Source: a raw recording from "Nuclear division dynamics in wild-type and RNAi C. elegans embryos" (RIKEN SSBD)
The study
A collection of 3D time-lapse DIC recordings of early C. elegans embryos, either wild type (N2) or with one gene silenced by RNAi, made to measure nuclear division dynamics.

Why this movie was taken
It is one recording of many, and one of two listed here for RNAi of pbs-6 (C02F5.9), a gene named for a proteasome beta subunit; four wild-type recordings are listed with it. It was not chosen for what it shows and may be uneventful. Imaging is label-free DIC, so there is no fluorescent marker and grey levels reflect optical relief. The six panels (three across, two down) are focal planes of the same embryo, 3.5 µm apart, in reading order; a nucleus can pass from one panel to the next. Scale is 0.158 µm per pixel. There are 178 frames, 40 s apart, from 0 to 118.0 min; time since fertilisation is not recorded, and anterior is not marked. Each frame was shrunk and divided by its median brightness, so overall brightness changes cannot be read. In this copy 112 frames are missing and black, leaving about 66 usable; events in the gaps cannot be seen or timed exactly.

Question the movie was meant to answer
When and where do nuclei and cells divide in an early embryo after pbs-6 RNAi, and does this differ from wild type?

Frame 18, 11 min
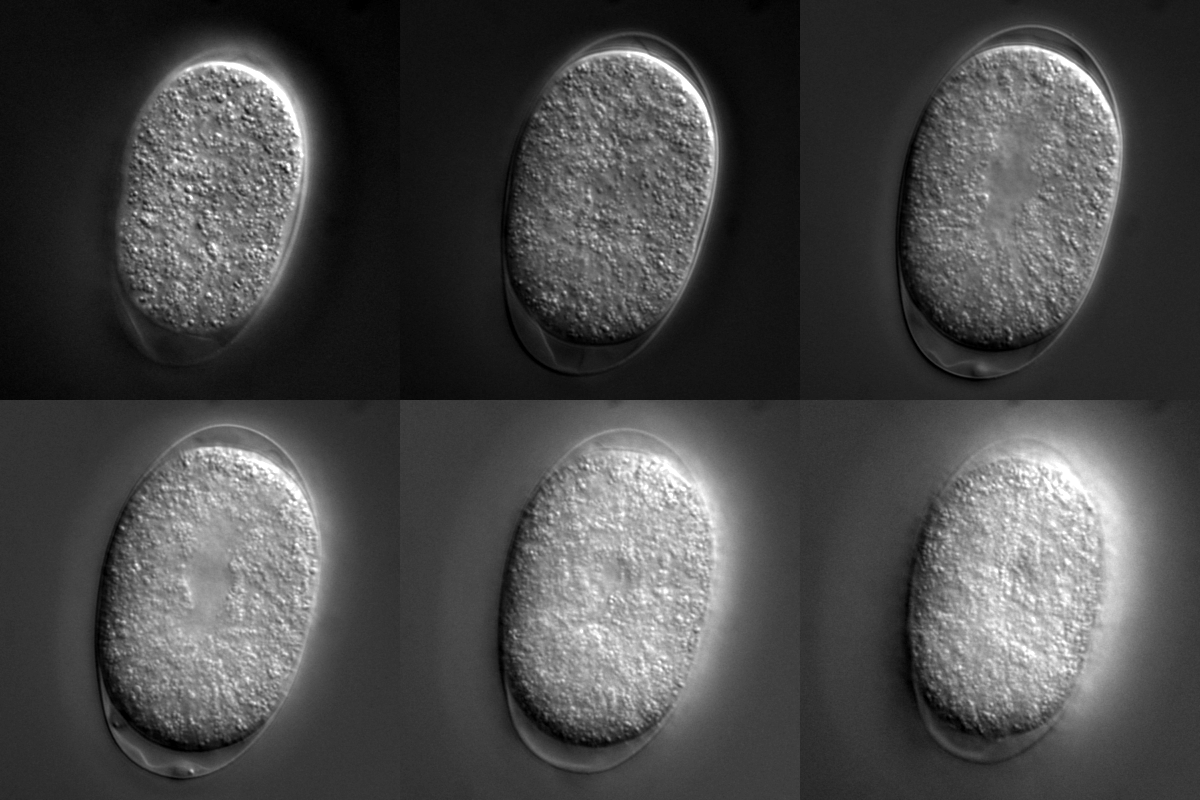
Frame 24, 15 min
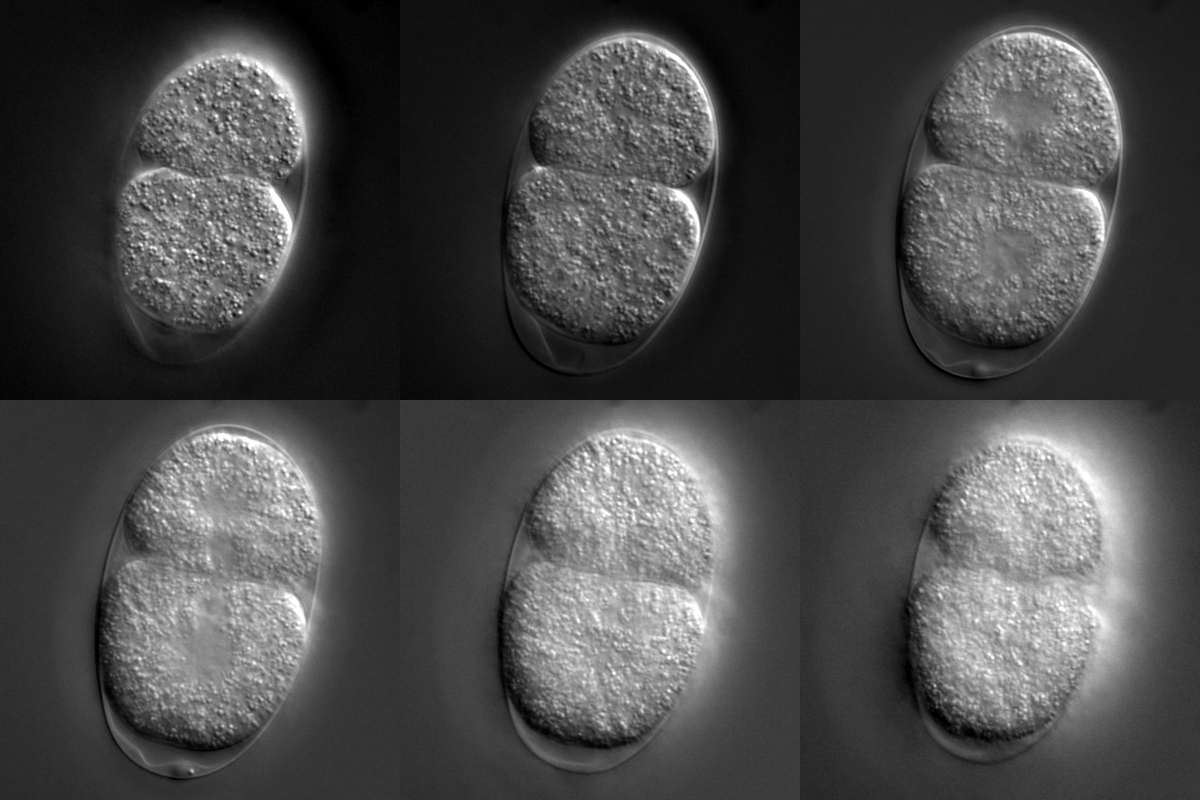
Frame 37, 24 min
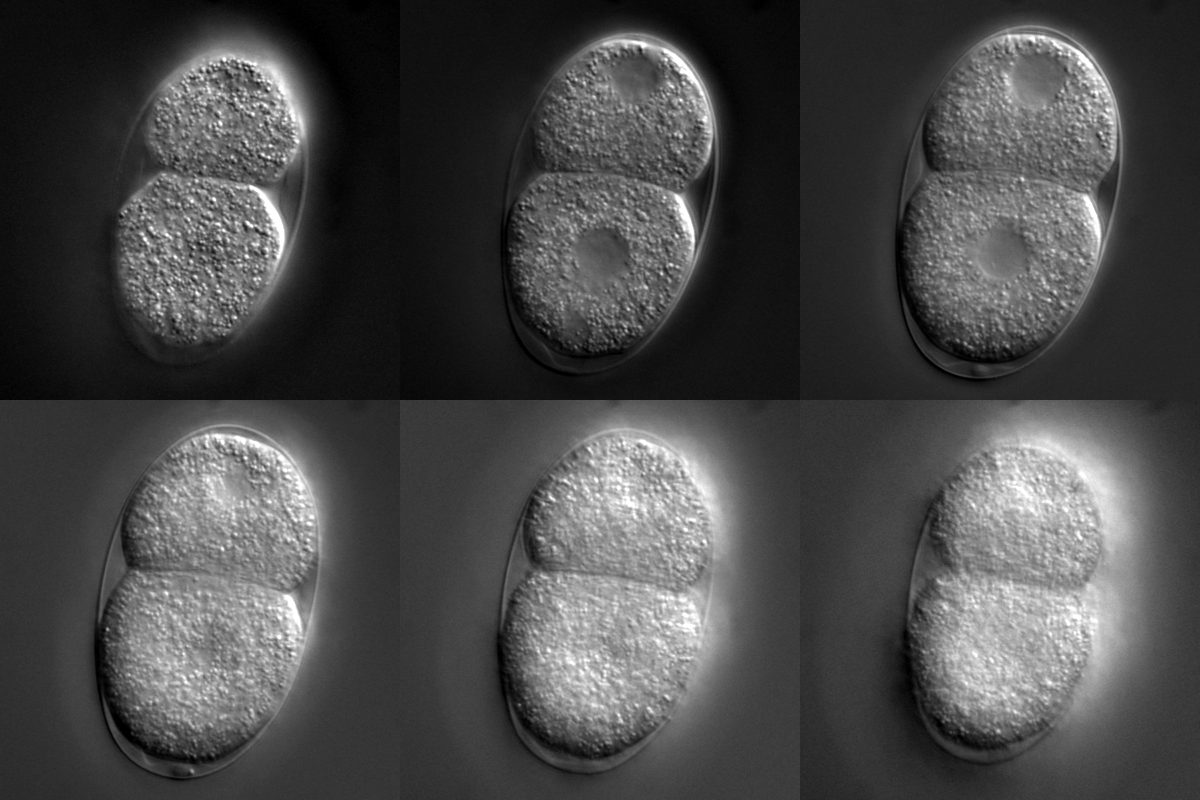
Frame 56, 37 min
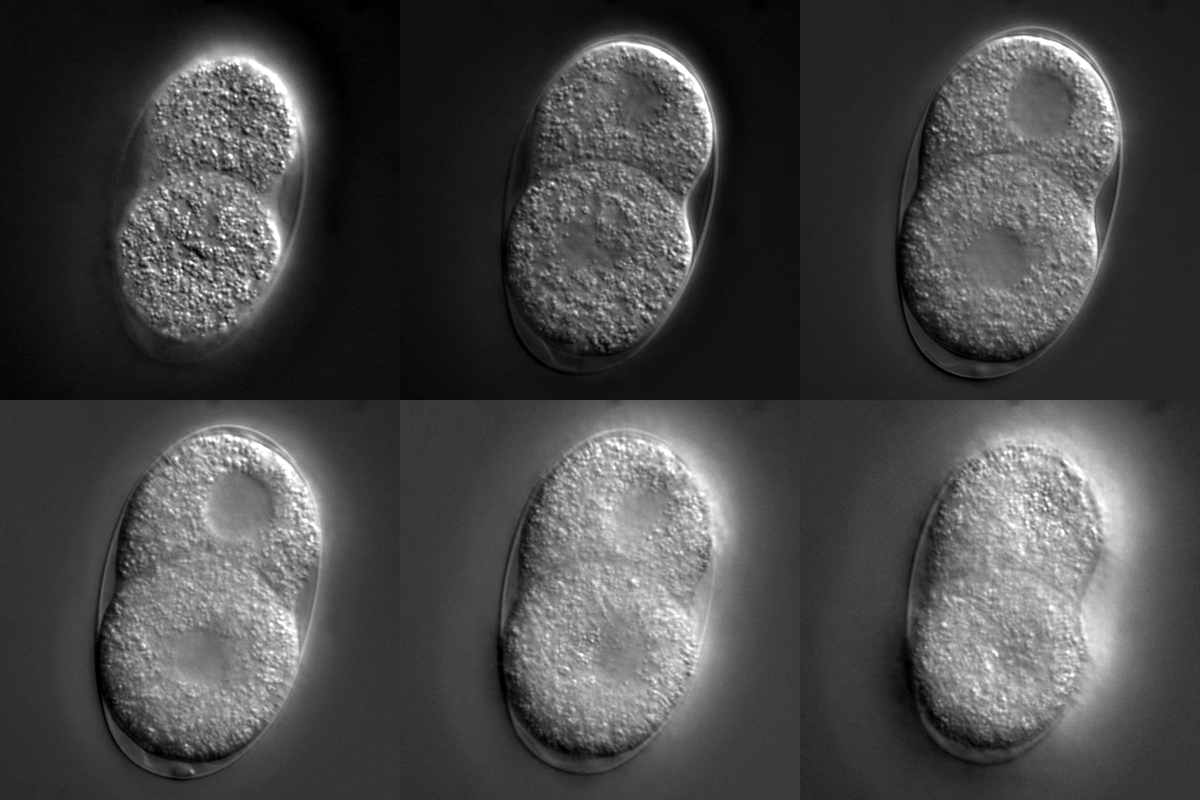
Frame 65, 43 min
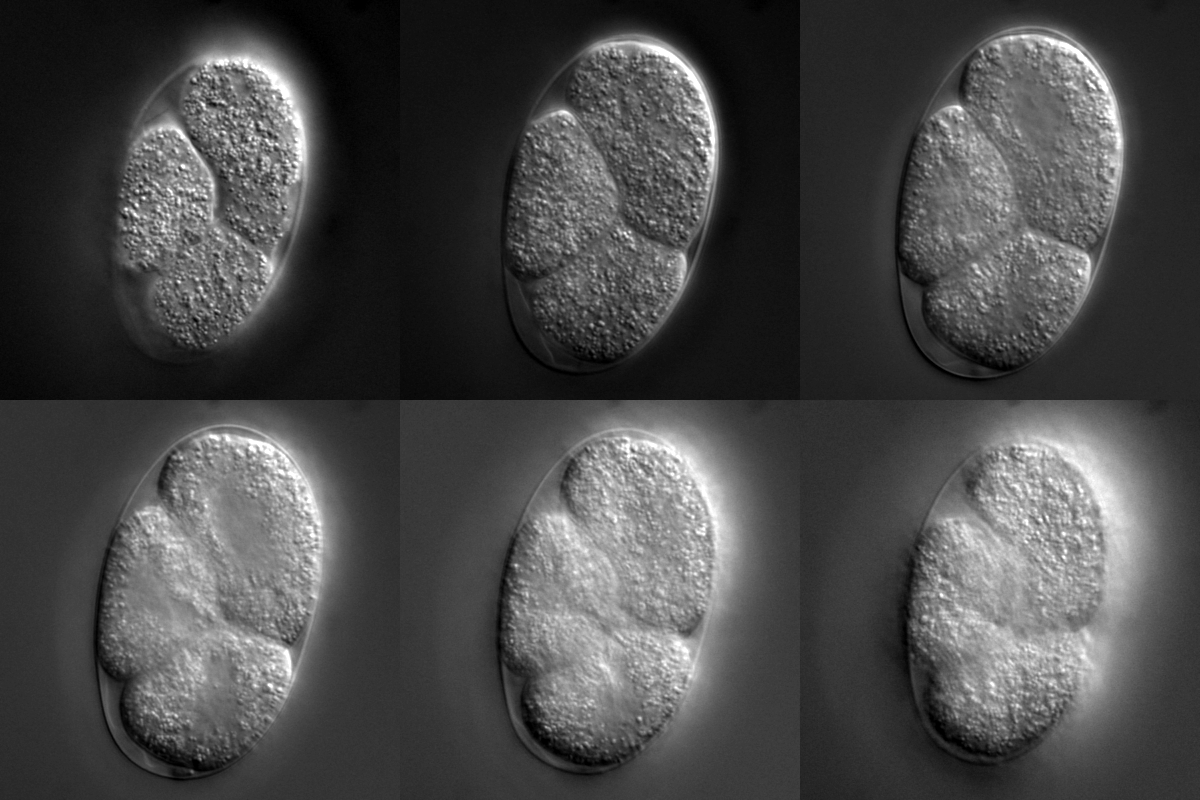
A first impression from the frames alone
Mitosis keeps near-normal speed while cycles double, which argues against a uniformly cold clock. Frames: P1 has a sharply bounded nucleus at 39 min and a partition at 45 min; C has an intact nucleus at 109 min and two daughters at 115 min; P2 is bounded at 72 min and cleft at 79 min. The zygote takes at most about 8 min from the last sharp pronuclear border to a partition. Each interval also includes any remaining prophase, so P1 and C mitosis lasted at most about 6 min. The notes give 4-5 min for wild-type zygote and AB mitosis, and cleavage-to-cleavage cycles here about twice wild type. Uniform twofold slowing, as cold should cause, predicts roughly 8-10 min mitoses. Inference: the added time is mainly between mitotic exit and the next envelope breakdown, so the cool-slide explanation in my summary is weaker than I stated. Prompt exit also argues against strong failure of cyclin B/securin destruction. If pbs-6 matters, it may act on replication, CDK1 activation or general physiology instead.

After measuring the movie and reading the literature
Longer gaps between divisions; division speed mostly untested
In this slow-developing worm embryo, the three later cells that could be compared with normal ones waited roughly twice as long between divisions, but whether the divisions themselves were less slowed could not be firmly shown for any of them, because many frames are missing.

Tests first: spared mitosis after the first division is firmly shown in 0 of 4 later cells and could not be tested in the second pbs-6 movie. A matched cold wild type, a temperature record and proof of knockdown do not exist here.

The first reader argued that this pbs-6 RNAi embryo doubles its cycles but divides at near-normal speed, so a cold slide cannot explain it. The frame readings are mostly right; the inference is not secure.

What is seen: cycles are long in 3 of 3 comparable cells (AB 1.8-2.6x, P1 1.9-2.5x, P2 1.6-2.1x). Interphase alone, from partition to the last bounded nucleus, is at least 18.7 min in AB, 23.4 in P1 and 28.7 in P2, against about 8, 10 and 14-16.4 in wild type (frames). Slowing also appears in the other pbs-6 embryo, but milder, 1.3-1.5x.

Mitosis was judged against each cell's own wild-type value. The zygote takes at most 8.0 min against about 6.3, so twofold is excluded. Yet its cycle is not known to be slow, so it cannot reject cooling that began later, and its first half, border loss to elongated anaphase, may be 1.0-2.7x. P1, the reader's main example, is bounded at 6.6 min while twofold predicts 6.0-6.6. AB, which was omitted, may be up to 2.2x. C has no wild-type value. P2 takes at most 4.7 min against 3.3-4, which leans toward spared mitosis but not beyond a 0.7 min scoring error in two wild-type cells.

Could the excerpt create this? Missing frames widen every interval and produced the apparent strength of the P1 and C argument. They cannot create the interphase lower bounds or the zygote exclusion. Planes were viewed singly, without projection or averaging; 3.5 µm spacing can hide a nuclear border, and I checked adjacent planes. Brightness normalisation does not affect timing.

Cold should stretch mitosis too: its fraction of time is temperature-independent in wild-type zygotes (PMC4415524). The nearest paper I opened, PMC2660272, reports slow early cycles in clk-2 and div-1 embryos, with separate S and M timing, so long interphase is a known kind of phenotype. What remains new is only its appearance in a pbs-6 RNAi embryo.

I put disproportionate interphase lengthening at about 50% and causation by pbs-6 at about 45%. Mechanism is untested; the normal-looking anaphases argue only against severe exit failure, by inference. The complete original frames would settle AB, P1, P2 and C.

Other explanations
1. Cooling or stress that began after the first mitosis, scaling interphase and mitosis alike (about 25%). FOR: the zygote mitosis is not slow overall; AB, P1 and C bounds permit it. AGAINST: P2, marginally.
2. Uniform slowing through the whole movie, including a steadily cold slide (about 10%). FOR: permitted by AB, P1 and C; early zygote mitosis may be slow; PMC4415524 reports a temperature-independent fraction of time in mitosis, so cold should stretch mitosis too. AGAINST: the whole zygote mitosis is at most 8.0 min where about 10-12.6 is predicted.
3. Other or undecided causes (about 15%), such as embryo health.
SAMPLING: the first reader's P1 and C argument does come from gaps plus an inflated 8-10 min prediction; the zygote exclusion and interphase lower bounds do not.
Within the interphase reading, replication or checkpoint delay, slow CDK1 activation and general physiology cannot be separated in DIC.

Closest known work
Nearest opened: PMC2660272. clk-2 mutants and div-1 RNAi delay early embryonic cycles; AB and P1 S and M phases were timed separately and the delay partly needs ATL-1/CHK-1. Same: slow early cycles, with an S-phase delay in P1 reported for div-1. Different: other genes, replicate embryos, 25 C. I could not open its M-phase table. Left as possibly new: only that a pbs-6 RNAi embryo shows long interphases.
PMC5058509 (opened): hydroxyurea lengthens pronuclear meeting to envelope breakdown but not migration; blastomeres differ. No proteasome knockdown in the passages read.
PMC4415524 (opened): in wild-type one-cell embryos the fraction of time in mitosis is temperature-independent within the thermal range; mitosis duration plateaus beyond it. Supports the test's premise, not later cells.
PMC5068962 and PMC8408604 (not opened, abstracts): CUL-2/LRR-1 and CDC-48 in replication and replisome disassembly; a possible route, untested.
PMC1847674 (not opened, abstract): strong APC/C loss arrests meiosis I, unlike this embryo.

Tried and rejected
TESTS THAT FAILED OR COULD NOT BE RUN: exact later mitosis durations (112 frames missing); spared mitosis in the other pbs-6 movie (bounds too wide); a matched cold wild type, control RNAi, temperature log or proof of knockdown (none supplied); S-phase or CDK1 markers (label-free); wild-type C mitosis (not scored); pronuclear meeting to breakdown in wild type (the recordings do not clearly include meeting), so normal first-interphase pace is not established; blinded or second scoring (not done).
REJECTED: texture timing for small cells, where neighbours and planes confuse it (a check used it on zygotes only); AB-daughter mitosis (bounded 64.7, divided by 71.3 min) and the bottom cell (bounded 93.3, anaphase 99.3, divided 103.3), too loosely sampled; extra P1 delay, unresolved because the AB-P1 gap is 2.0-6.6 min v about 1.3-2 in wild type. P2-EMS daughter nuclei were still hazy at 48.0 and round at 50.7 min, too sparse to use. The first reader's generic 8-10 min prediction was replaced by cell-specific values.

